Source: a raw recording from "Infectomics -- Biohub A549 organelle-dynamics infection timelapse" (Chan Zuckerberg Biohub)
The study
Live A549 human lung adenocarcinoma cells carrying fluorescent reporters are filmed in 3D on a combined label-free and light-sheet microscope, to follow organelles with and without flavivirus infection. With this marker the archive holds 30 dengue fields (MOI 5) and 6 uninfected fields.

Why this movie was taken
It is one field of that collection, not chosen for what it shows. Its label is dengue virus, MOI 5. Row C wells look unlike row D whatever their label, so an unrecorded treatment is possible. Left panel: green = SEC61B (endoplasmic reticulum), magenta = pAL40 (viral infection reporter). From general knowledge, not the record, such sensors are anchored in the endoplasmic reticulum and move into the nucleus once the viral protease cuts them. Right panel: label-free phase, same field, one plane. 67 frames, 30 min apart, 3 to 36 h after infection (taking the archive's time as the first frame); 0.227 µm per pixel. Fluorescence is a projection that may miss part of the cells' depth, with gamma 0.7 and fixed contrast; the brightest parts can saturate. Bleaching, drift and focus are uncorrected.

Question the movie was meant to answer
Do the endoplasmic reticulum, the location of the infection reporter, and cell shape, number or survival change over this period, and if so when and in which cells?

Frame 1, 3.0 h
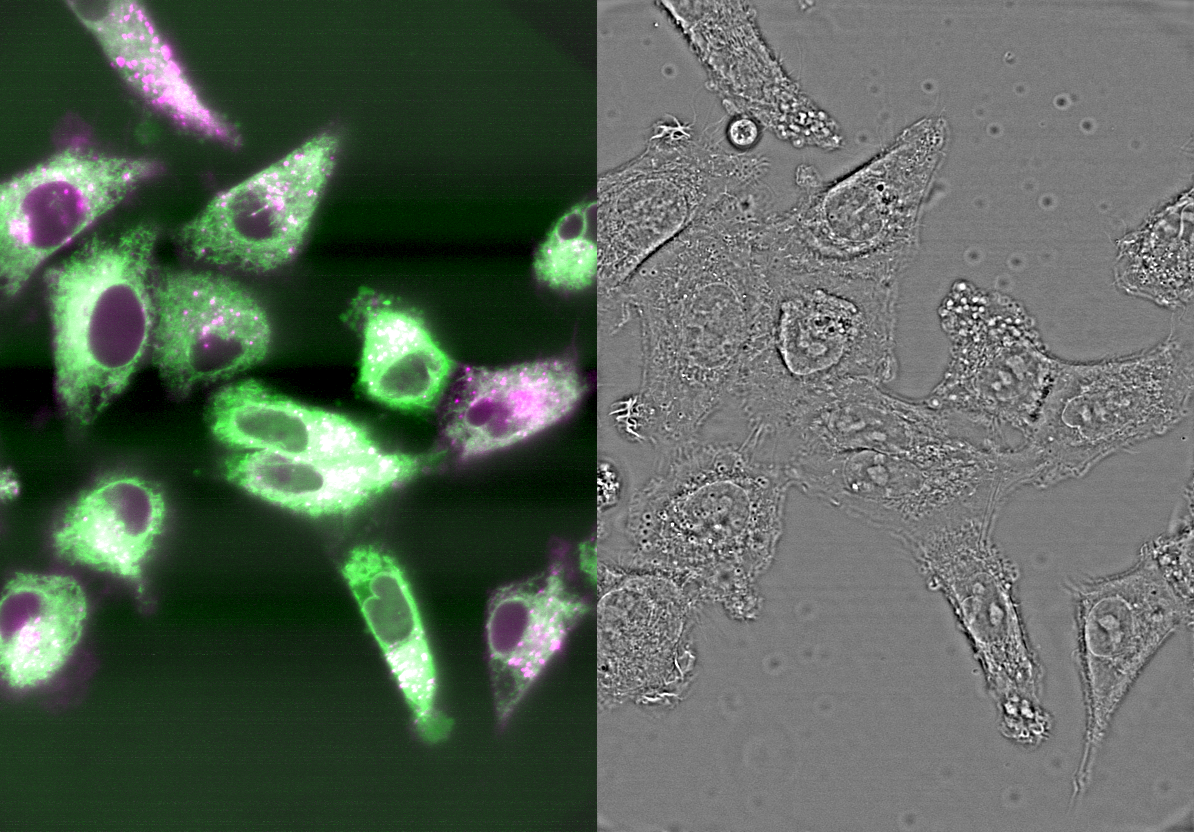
These A549 lung epithelial cells carry a reporter on SEC61B, a subunit of the translocon that threads new proteins into the endoplasmic reticulum, so it outlines the ER and the continuous nuclear envelope. Dengue depends on this organelle: in other work its genome is translated at ER membranes into a polyprotein, cut partly by the viral NS2B-NS3 protease, and copied in pockets of remodelled ER. The pAL40 sensor should report that protease by moving from ER to nucleus. The experiment asks whether and when this happens, and what it costs the cell.

At 3 h the cells look largely intact. Most are spread and attached, with oval nuclei and visible nucleoli, and SEC61B forms a fine peripheral network that thickens beside the nucleus. Expression varies widely: some cells are rich in SEC61B, others in pAL40, which sits in the cytoplasm with bright puncta, possibly aggregates or lysosomes. Several nuclei already hold weak, diffuse pAL40. This is probably basal leakage or out-of-focus signal, since little protease is expected so early, so only a later rise within a cell would count as infection. One pair of nuclei shares continuous-looking ER, suggesting a binucleate cell or closely apposed sisters. A few cells bear vesicle-filled ends, so some stress may predate viral effects.

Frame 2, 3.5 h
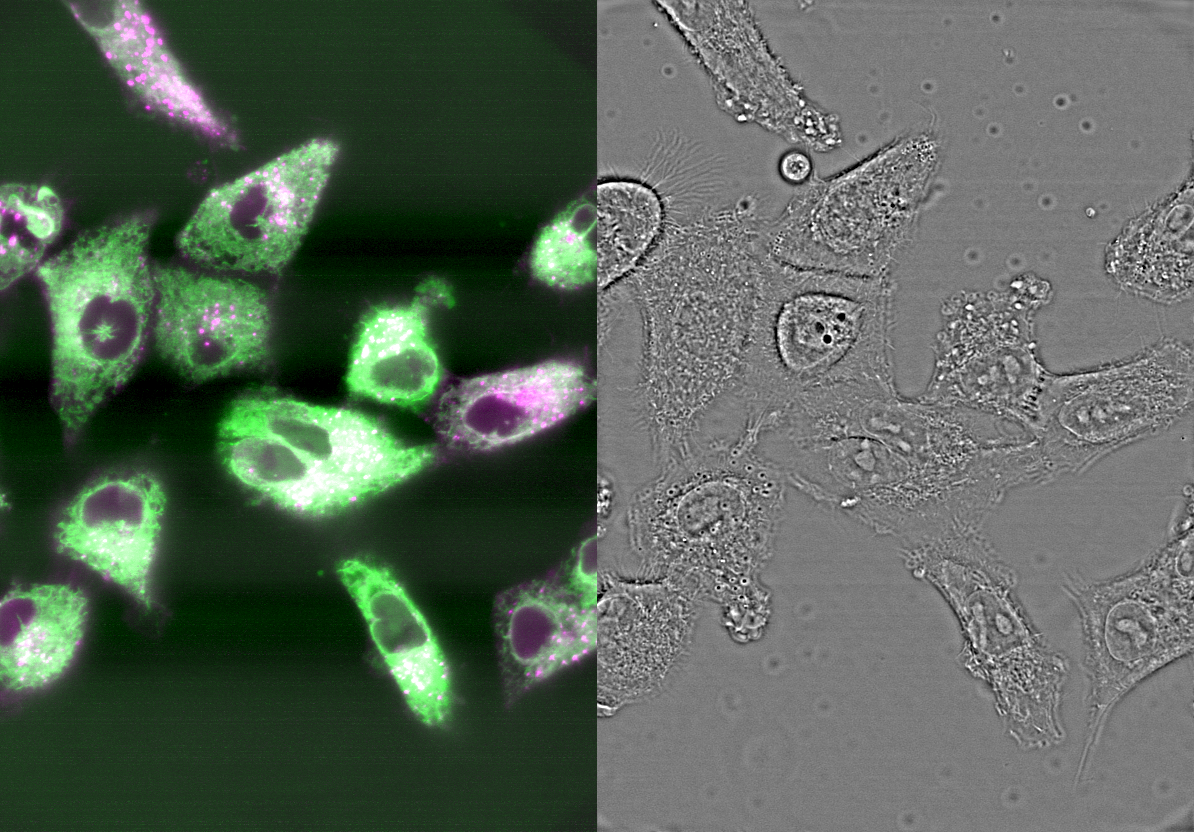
One cell at the left edge has rounded up within half an hour, probably to enter mitosis. Its margin is now smooth and domed, with fine retraction fibres marking where it had been spread. Its oval nucleus is no longer recognisable, and SEC61B has gathered into thick, curved sheets around a region that excludes it. In other dividing cells, the ER is reorganised and cleared from the spindle in this way. Early death is less likely without obvious fragmentation, but later frames must decide.

The neighbouring cell's nucleus has become smaller and notched, with a star of SEC61B across it. This probably marks nuclear-envelope folds, perhaps drawn in by centrosomal microtubules in prophase, although the cell remains flat.

The elongated lower cell has replaced its vesicle-filled tip with a flatter, spread end, so such ends can be transient protrusions or retractions rather than the lasting stress I suggested. No intact nucleus clearly gains pAL40, so protease activity remains undetected.

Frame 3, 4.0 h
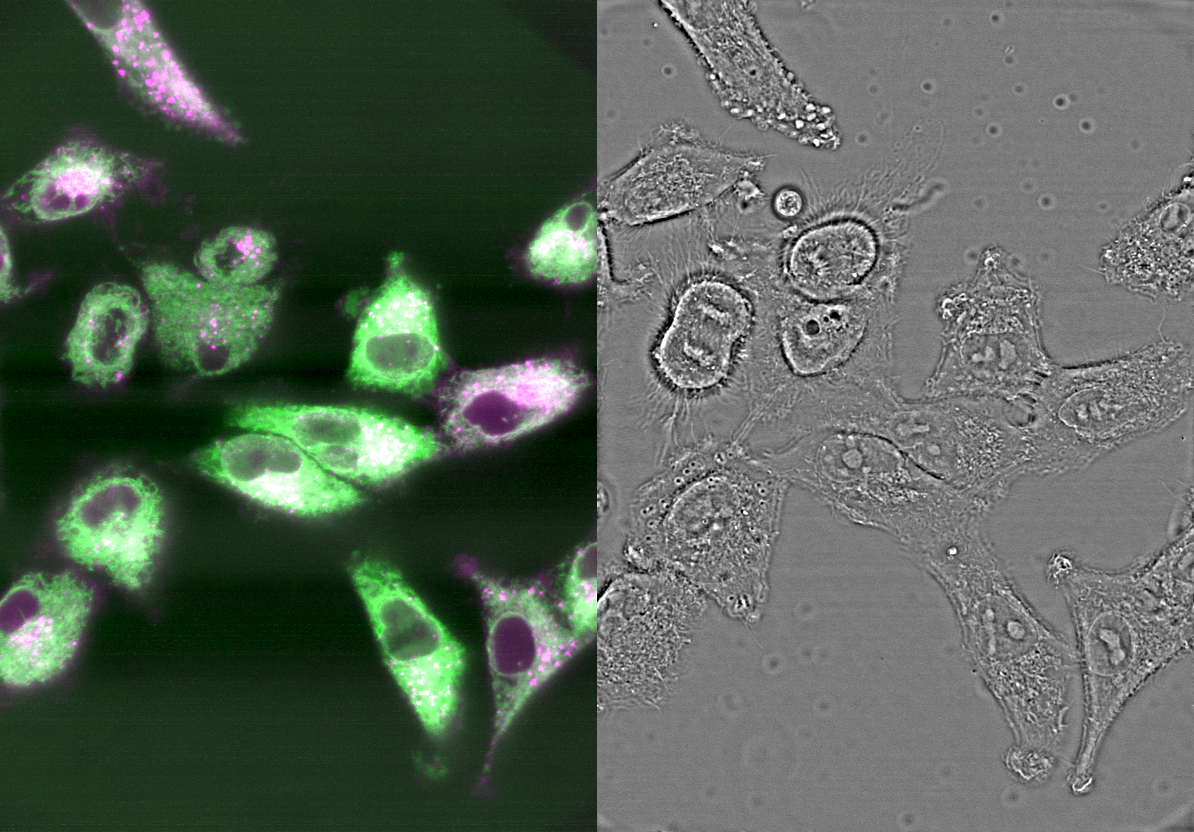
Cell division now dominates this part of the field, so dengue exposure has not stopped these cells from passing through mitosis. The flat cell with the star-shaped envelope folds has rounded up. Phase shows two parallel bars, probably chromosome sets separating in anaphase, while SEC61B surrounds an elongated central region. This supports the prophase reading. Its upper neighbour has also rounded, leaving retraction fibres, and its ER now encircles a cleared centre, probably earlier in mitosis.

The rounded left-edge cell has been replaced by a spread cell and another at the edge, probably its daughters, although cytokinesis fell between frames. The spread cell has a lobed nuclear region with pAL40 clustered over and beside it. This looks more like gathered puncta than protease-driven nuclear entry; envelope breakdown could also let soluble reporter into new nuclei.

A clear gap now divides the pair with seemingly shared ER, so they are separate, closely apposed cells. The upper one shows an additional small nucleus or nuclear lobe.

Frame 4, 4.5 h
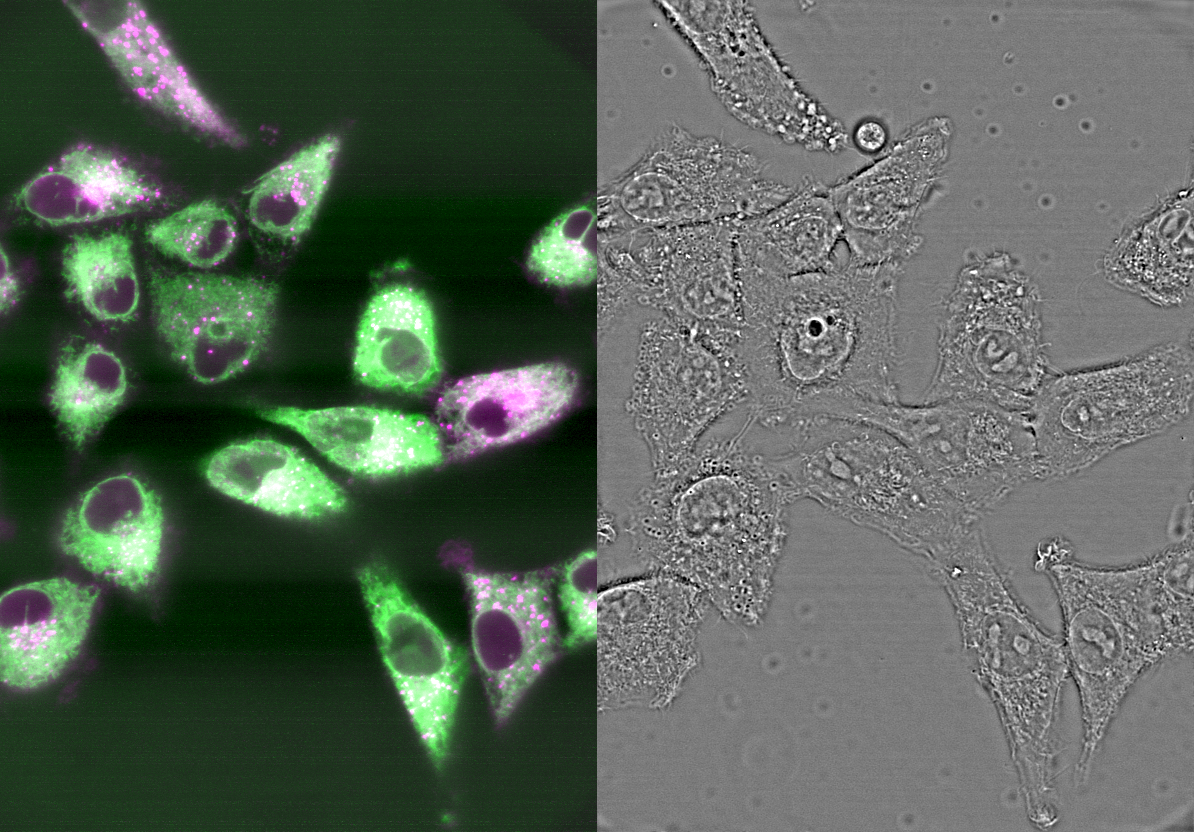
Both rounded cells have finished dividing, and each has been replaced by two smaller, spread daughters, so mitotic exit, cytokinesis and respreading took no more than about 30 minutes. This confirms mitosis rather than early death. The daughters have rebuilt their nuclear envelopes: SEC61B again rims each nucleus, with notches or short folds in several, and the ER is massed mainly to one side. Both upper daughters contain pAL40 puncta, with the tighter cluster beside the nucleus in the outer one, suggesting the mother's cluster was partitioned between them.

The earlier spread daughter at upper left now has a larger, smoother nucleus, consistent with re-expansion in early G1. New nuclei hold only weak, diffuse pAL40, as in undivided neighbours, so there is still no sign of protease cleavage.

The flat cell between the divisions has a SEC61B ring at its nuclear edge, matching a phase-dark inclusion that indents the nucleus. Nucleoli, which are dense, look bright in this phase image, so the inclusion is probably less dense than cytoplasm: a fluid-filled vacuole rather than a lipid droplet, whose refractive index is high (PMC6027917). The extra nuclear lobe noted earlier is no longer distinct, favouring a lobe over a micronucleus.

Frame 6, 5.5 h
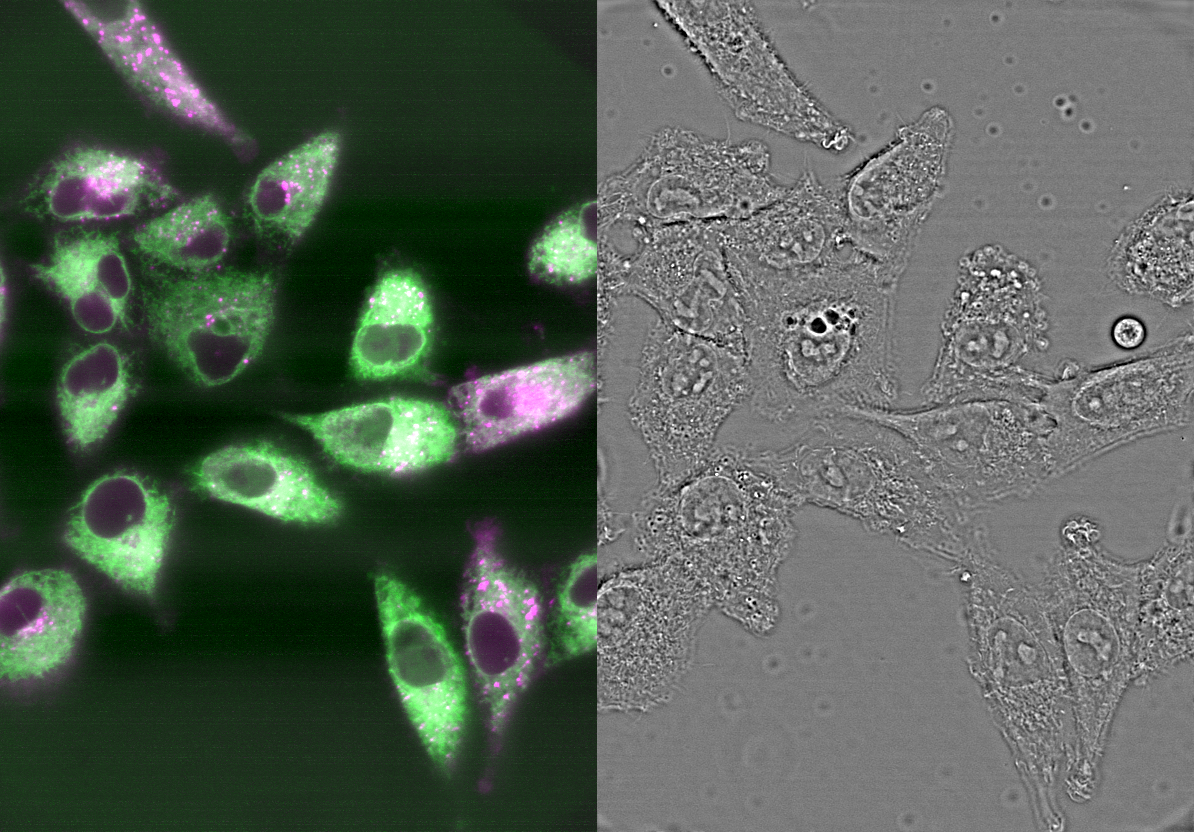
The new daughters continue into early interphase, their nuclei enlarging and their ER spreading into finer peripheral networks. The upper daughter of the lower division is the exception: its folded nucleus has resolved into two SEC61B-rimmed compartments pressed together. This is probably a deeply cleft nucleus, although two separate nuclei after uneven chromosome segregation would look the same. The spread upper-left daughter again has a lobed nucleus, with pAL40 clustered at the notch, possibly near the centrosome.

The flat cell has gone from one or two phase-dark inclusions to a cluster beside the nucleus. SEC61B still rings one, and the nucleus remains dented, so low-density, probably fluid-filled vacuoles are accumulating; a viral cause is unproven.

The pAL40-rich cell at right masses reporter over one side of its nucleus, but overlapping cytoplasm in the projection could explain this. The lower pAL40 cell has narrowed into a spindle with blebbed, SEC61B-poor ends. No nucleus shows convincing pAL40 entry, and no cell has died.

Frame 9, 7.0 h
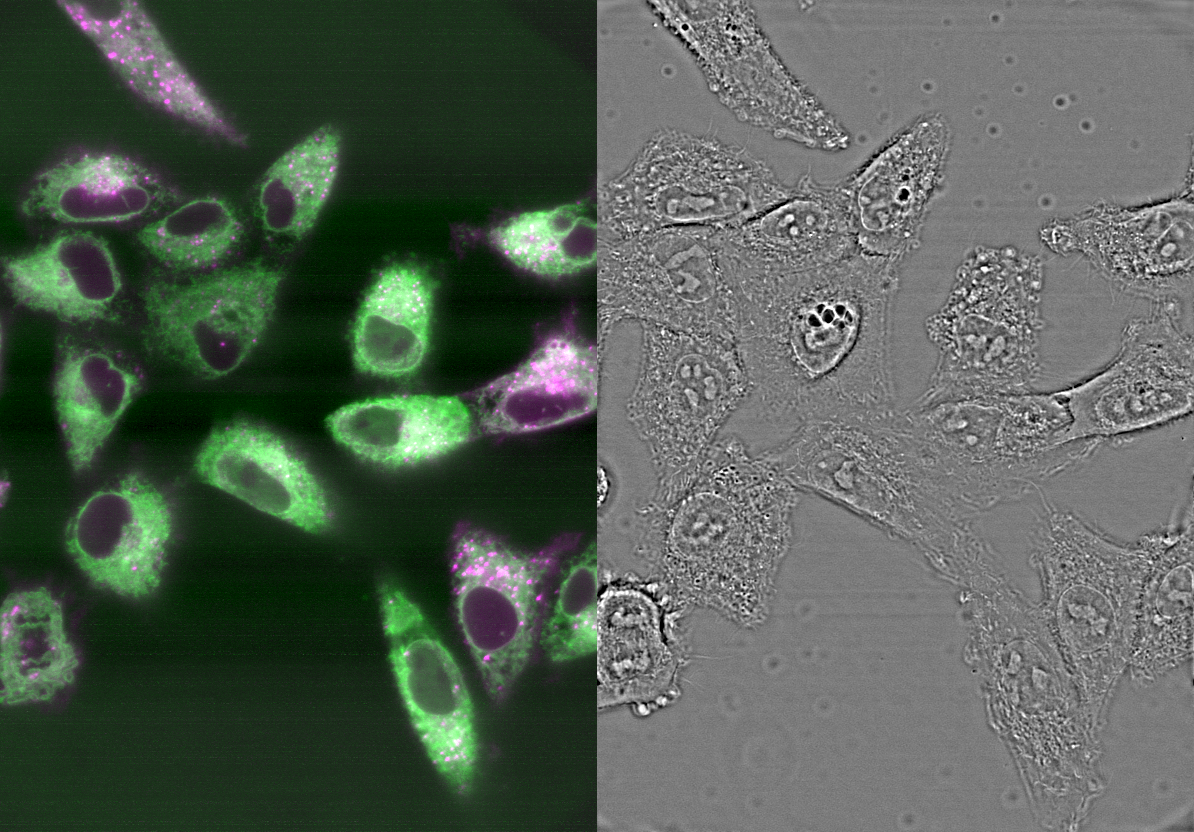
The lower-left cell has entered mitosis, so division continues at 7 h without any sign of a viral block. It was still flat at 6.0 h, rounded by 6.5 h and now shows two parallel phase bars, probably separating chromosome sets. SEC61B surrounds the cleared spindle region, while blebs at the margin may release cortical pressure as the cell elongates. The SEC61B line across its nucleus up to 6.0 h was probably another pre-mitotic envelope fold.

The daughter with two nuclear compartments now has one smooth oval nucleus, favouring a transient deep cleft over missegregation. The pAL40-rich cell at right has a clearly dark nucleus beside its reporter mass, supporting cytoplasmic overlap rather than nuclear entry. The lower pAL40 cell has withdrawn its narrow ends and respread behind thin, SEC61B-poor protrusions, so its spindle shape was reversible. It also formed a round vacuole that excluded SEC61B at 6.0-6.5 h and lost it by 7.0 h, so these compartments can come and go within an hour.

Inclusions still dent the flat cell's nucleus. No nucleus convincingly gains pAL40, and no death is evident.

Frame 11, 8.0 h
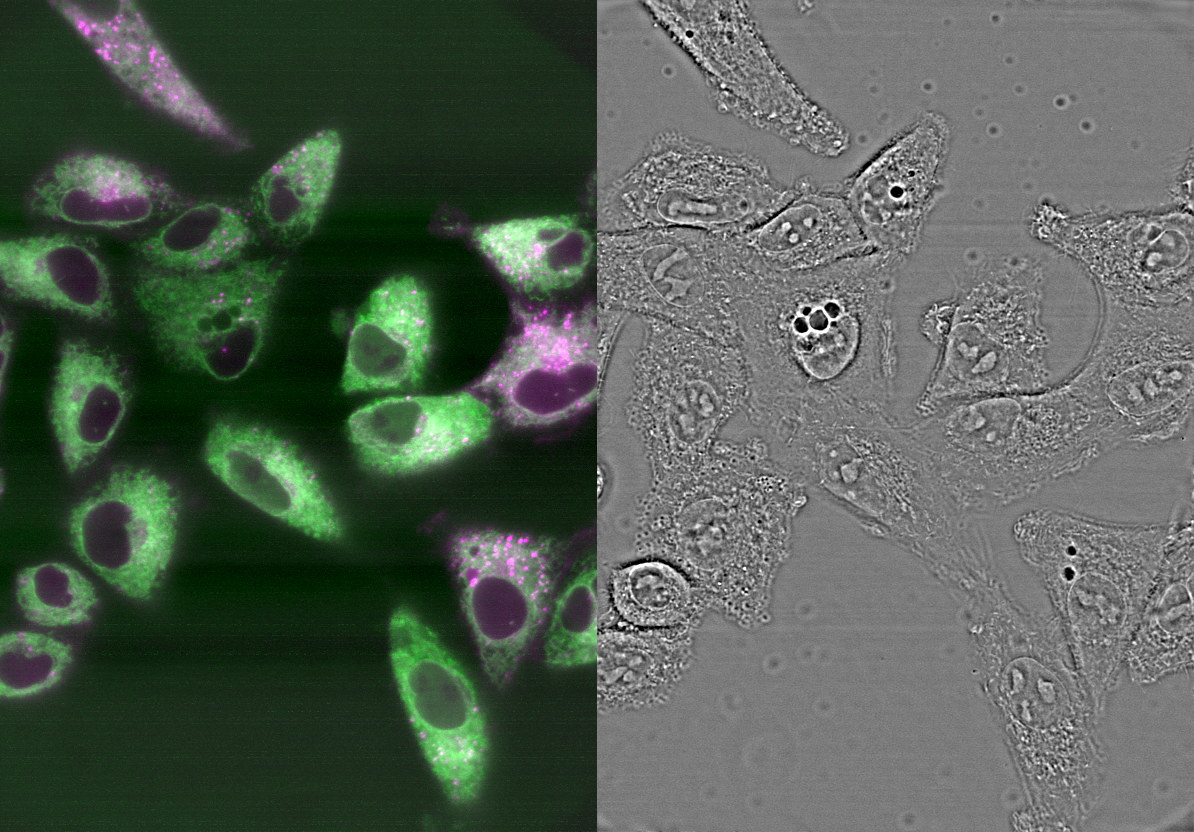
The lower-left cell has completed division, its two daughters present by 7.5 h with rebuilt SEC61B-rimmed nuclei, confirming the anaphase reading. One daughter has flattened, while the other remains rounder and phase-bright, so respreading is uneven between sisters.

Inclusions now look like a wider feature of these cells. The flat cell's have enlarged into clear round voids in SEC61B against the nucleus. In the tapered cell above it, several small ones give way to one large one, suggesting fusion. The lower pAL40 cell, which has broadened behind a fan-shaped edge, had none at 7.0-7.5 h but has two by 8.0 h, its second such episode after the single vacuole at 6.0-6.5 h. This speed favours fluid-filled vacuoles, perhaps macropinosomes, over lipid droplets, which usually grow more slowly; a viral cause remains unproven.

Cells remain motile: the central cell briefly reached toward its upper-right neighbour and withdrew, while the right pAL40 cell extended to that neighbour, making a smooth concave edge, probably under tension. Nuclear pAL40 has not risen, and no cell has died.

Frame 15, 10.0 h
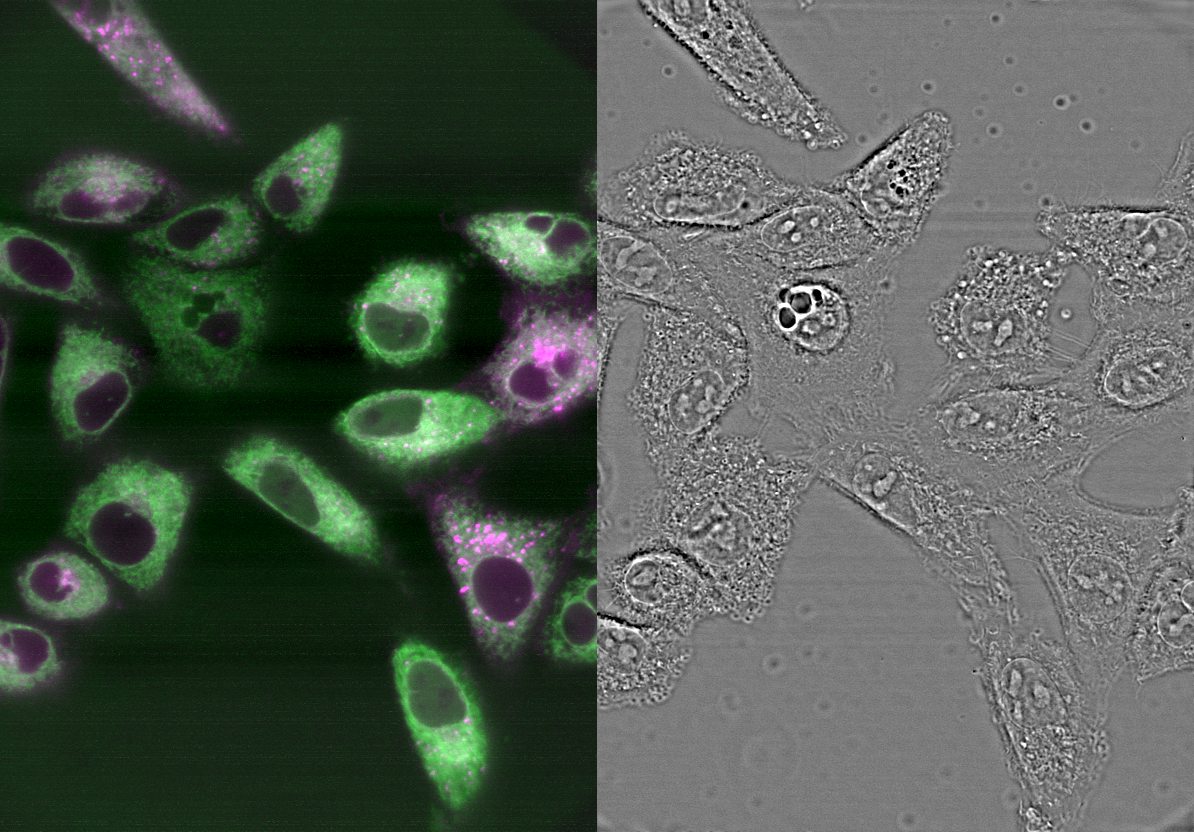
No cell divides or dies between 8 and 10 h; the main change is in how the cells arrange their internal compartments. In the pAL40-rich right cell, scattered puncta gather by 9 h into a dense cluster, while the nucleus becomes notched around it. This probably reflects microtubule-based transport toward the centrosome. The nuclear compartments stay darker than the cluster, so this is not evidence of protease cleavage. A similar pAL40 focus appears beside the folded nucleus of the rounder lower-left daughter, which is now flatter.

The lower pAL40 cell loses both vacuoles by 8.5 h, supporting short-lived fluid compartments. In the tapered cell, the large vacuole gives way to several small ones by 9 h, so the fusion I suggested is not a one-way trend. The flat cell's persist and press on its nucleus.

The right cell also extends a SEC61B-poor, pAL40-containing lamella, nearly closing the gap beside the central cell, which has become rounder with vesicle-rich margins.

